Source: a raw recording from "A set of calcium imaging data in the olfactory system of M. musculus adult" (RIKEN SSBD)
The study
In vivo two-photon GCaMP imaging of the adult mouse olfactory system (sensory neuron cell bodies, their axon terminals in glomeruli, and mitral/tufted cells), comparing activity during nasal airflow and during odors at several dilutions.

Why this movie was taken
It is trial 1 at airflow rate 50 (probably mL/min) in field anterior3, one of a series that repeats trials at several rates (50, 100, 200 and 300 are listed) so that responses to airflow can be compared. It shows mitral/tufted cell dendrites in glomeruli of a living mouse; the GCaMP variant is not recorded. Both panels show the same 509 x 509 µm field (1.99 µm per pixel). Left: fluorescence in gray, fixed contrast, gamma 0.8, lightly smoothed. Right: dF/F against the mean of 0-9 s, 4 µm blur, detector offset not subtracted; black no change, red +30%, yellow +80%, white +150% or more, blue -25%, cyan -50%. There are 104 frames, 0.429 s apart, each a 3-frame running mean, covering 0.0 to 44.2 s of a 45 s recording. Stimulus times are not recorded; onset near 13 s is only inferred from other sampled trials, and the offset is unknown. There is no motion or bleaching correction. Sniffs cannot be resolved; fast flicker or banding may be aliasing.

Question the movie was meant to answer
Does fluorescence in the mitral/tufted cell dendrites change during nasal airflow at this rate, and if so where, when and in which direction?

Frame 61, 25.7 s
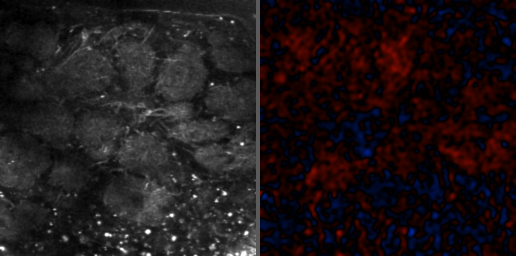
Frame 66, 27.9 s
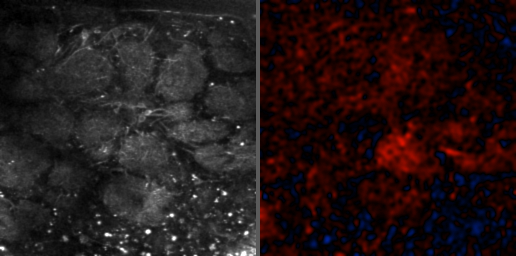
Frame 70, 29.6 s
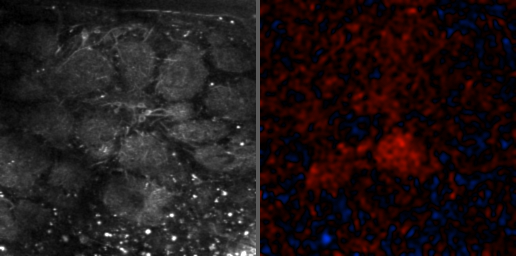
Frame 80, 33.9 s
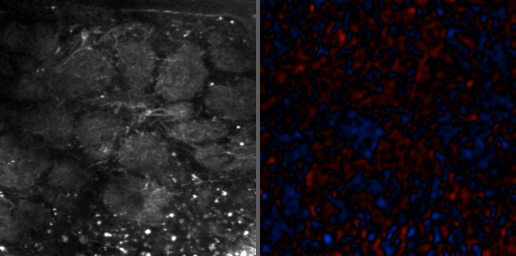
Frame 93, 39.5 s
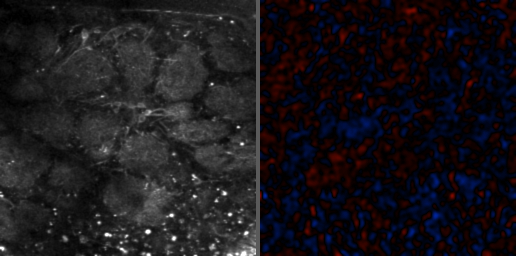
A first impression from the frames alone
A glomerulus with a brief airflow response later has the strongest and longest second-wave response. Frames: this glomerulus joins the onset response moderately (nearly +60% by the notes) and is down to about +10% by 15.9 s, while glomeruli left and right of the strands stay near or above +100%. It then becomes the strongest site of the second wave, about +13-16% from 27.9 to 30.5 s inside a sharp border, with a stronger patch where dendrites approach, and keeps a faint excess to about 35 s. The notes report that it also leads the late wave in repeat trials. Inference: fast loss of the onset response and a strong late response may share a cause, such as strong feed-forward inhibition followed by rebound or release, or sensory axons sensitive to the change in airflow. Returning breath-driven input is an alternative. The air offset is only inferred, near 23-24.5 s.

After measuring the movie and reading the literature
Briefly driven glomerulus glows again after the airflow
In all four repeats of a gentle airflow test in one mouse field, one cluster of nerve endings in the smell centre lost its first response quickly and brightened again at about 26 to 35 seconds, probably after the air had stopped, but a neighbour whose first response lasted longer did much the same, so quick fading does not by itself explain the later glow.

The cause of this second wave cannot be tested here: airflow duration never varies, there is no no-air trial, and breathing and valve times are missing. What follows is one field in one animal.

Mitral and tufted cell dendrites gather in glomeruli, each fed by one class of sensory neuron. When air starts, nearly the whole field brightens. The target glomerulus (T), just below the central dendritic strands, rises 87% and by about 16 s keeps 13% of that, while its neighbours beside the strands keep about half. It keeps the least of any region in 4 of 4 rate-50 trials, though by time to 20% of peak it is fastest alone in only 2 of 4. It dips, then rises to about +23% at 28 s, averaging +20% over 27.5-31 s against 0.9% SD before the stimulus and +9.5% in the surrounding ring. Drift, clipping, ROI size and the running mean do not account for this.

The late rise recurs in T in the three other rate-50 trials (+10 to +15%), and late maps correlate at 0.65-0.72. T leads at 27.5-31 s in 2 of 4 trials by relative change and 4 of 4 by absolute change. The dim glomerulus F starts 0.9-2.1 s earlier in 4 of 4 and leads in the other two. T's wave is weaker at rate 100 and close to noise at 300 until after 31 s; F's remains at +21% (one trial each).

The proposed link between quick loss and strong return is not supported. The correlation is negative in 6 of 6 movies but weak (rho -0.40, p=0.17; -0.29 without T), and 13 regions are too few to exclude it. F fades slowly yet returns as strongly. L dips most in 3 of 4 trials and hardly returns. Onset size relates better: weakly driven regions return more (rho -0.73, p=0.005 averaged), but only 2 of 4 single trials reach p<0.05.

At rate 300, 11 of 15 regions stay active and all 11 fall by half at 23.2-24.0 s, so air probably stops near 23 s and the second wave probably follows it. I favour returning or altered nasal input (about 55%): breathing, pressure or odor clearance, or sensory axons. Rebound and a delayed onset response remain possible.

The nearest paper opened reports that sniff bursts at odor offset imitate responses in mitral/tufted glomeruli; OFF responses to odor are also known. What is left as new is the repeatable F-then-T order with plain airflow. The probable source, Iwata et al. 2017, could not be opened and may already plot it. The deciding test is varied airflow duration with valve and breathing traces, imaging axon terminals in T and F.

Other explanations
1) Rapid inhibition then rebound, shared with fast loss (reader's idea; 10-15%). For: T keeps least of its peak in 4 of 4, dips, then rises; the decay-late correlation is negative in 6 of 6 movies. Against: it is weak (four-trial mean, n=13, rho -0.40, p=0.17; without T -0.29, p=0.35; no single movie below p=0.05 with n=13, 300 closest at 0.052). That is underpowered, so not excluded. F keeps 40% yet returns as strongly (14.5 vs 14.3%). L dips most in 3 of 4 rate-50 trials and returns 2%; T dips most in one. Across T's own trials the least residual (trial 2, 6%) does not give the largest late wave (12%; trial 1, 13% and 20%). Inhibition was not measured.
2) Delayed ON response independent of offset (15%): cannot be excluded; duration never varies.
3) Residual or contaminant odor clearing late from line or nose (within the best explanation; about 15-20% alone). A similar caveat is printed in PMC6597857.
4) Movement, focus or display artefact (<3%).
5) Blood flow or neuropil haze: the ring around T rises 3.5-9.5% in rate-50 trials, so part of the rise may be shared; T exceeds it in 6 of 6 movies.
Remainder: unknown.

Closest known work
Nearest: PMC3610170 (passages opened): mitral/tufted glomerular GCaMP2 imaging; sniff bursts at odor offset can give apparent offset responses. Same: post-stimulus rise in these glomeruli. Differs: odor, sniffing measured.
PMC3578271 (passages opened): OFF calcium responses in mouse juxtaglomerular neurons, latency follows odor duration. Differs: odor, cell type, proper duration test.
PMC4219419 (passages opened): mitral cells occasionally show off-responses to odor.
PMC6597857 (passages opened): small transients after odor attributed to incomplete clearance.
PMC8059884 (passages opened): mitral/tufted calcium suppression nearly always matches suppressed glutamate; odor, no late wave.
PMC3027679 (passages opened): deodorized airflow patterns rat mitral/tufted activity; no late wave in passages read.
PMC13116878 (passages opened): summarises airflow responses in about half of axon glomeruli and in 80% of glomeruli for mitral dendrites.
Left as new: a repeatable late wave to plain airflow with a fixed glomerular order (F then T), only in this one field.

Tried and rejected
Clipping, drift, ROI size, baseline choice and ring haze do not remove T's late rise. The data are a 3-frame running mean (about 1.3 s), and my half-rise times add a further 3-point smooth: this can blur times by about a second and makes the F-T lag and the decay ranks coarse, but cannot make a 10 s wave or its borders. The fixed scale clips R and the tuft at onset, so their fractions left are if anything overestimated. Trial-order bleaching: late T is not a simple decline (20, 12, 10.5, 15%).
Corrected from my first draft after rechecking: T is not first at 31-33 s in the main movie (F is, 10.6 vs 8.9%); T is not among the fastest by time to 20% in trial 4; L dips most in 3 of 4, not all. The 15-ROI test had one nominal p=0.05 for decay vs late (trial 2) that did not hold with 13 ROIs and the 27.5-31 s window.
A check failed on an import; a check used a 248 px crop, corrected to 256 in a check. 300_3 and 200_3 not opened (five-movie limit).

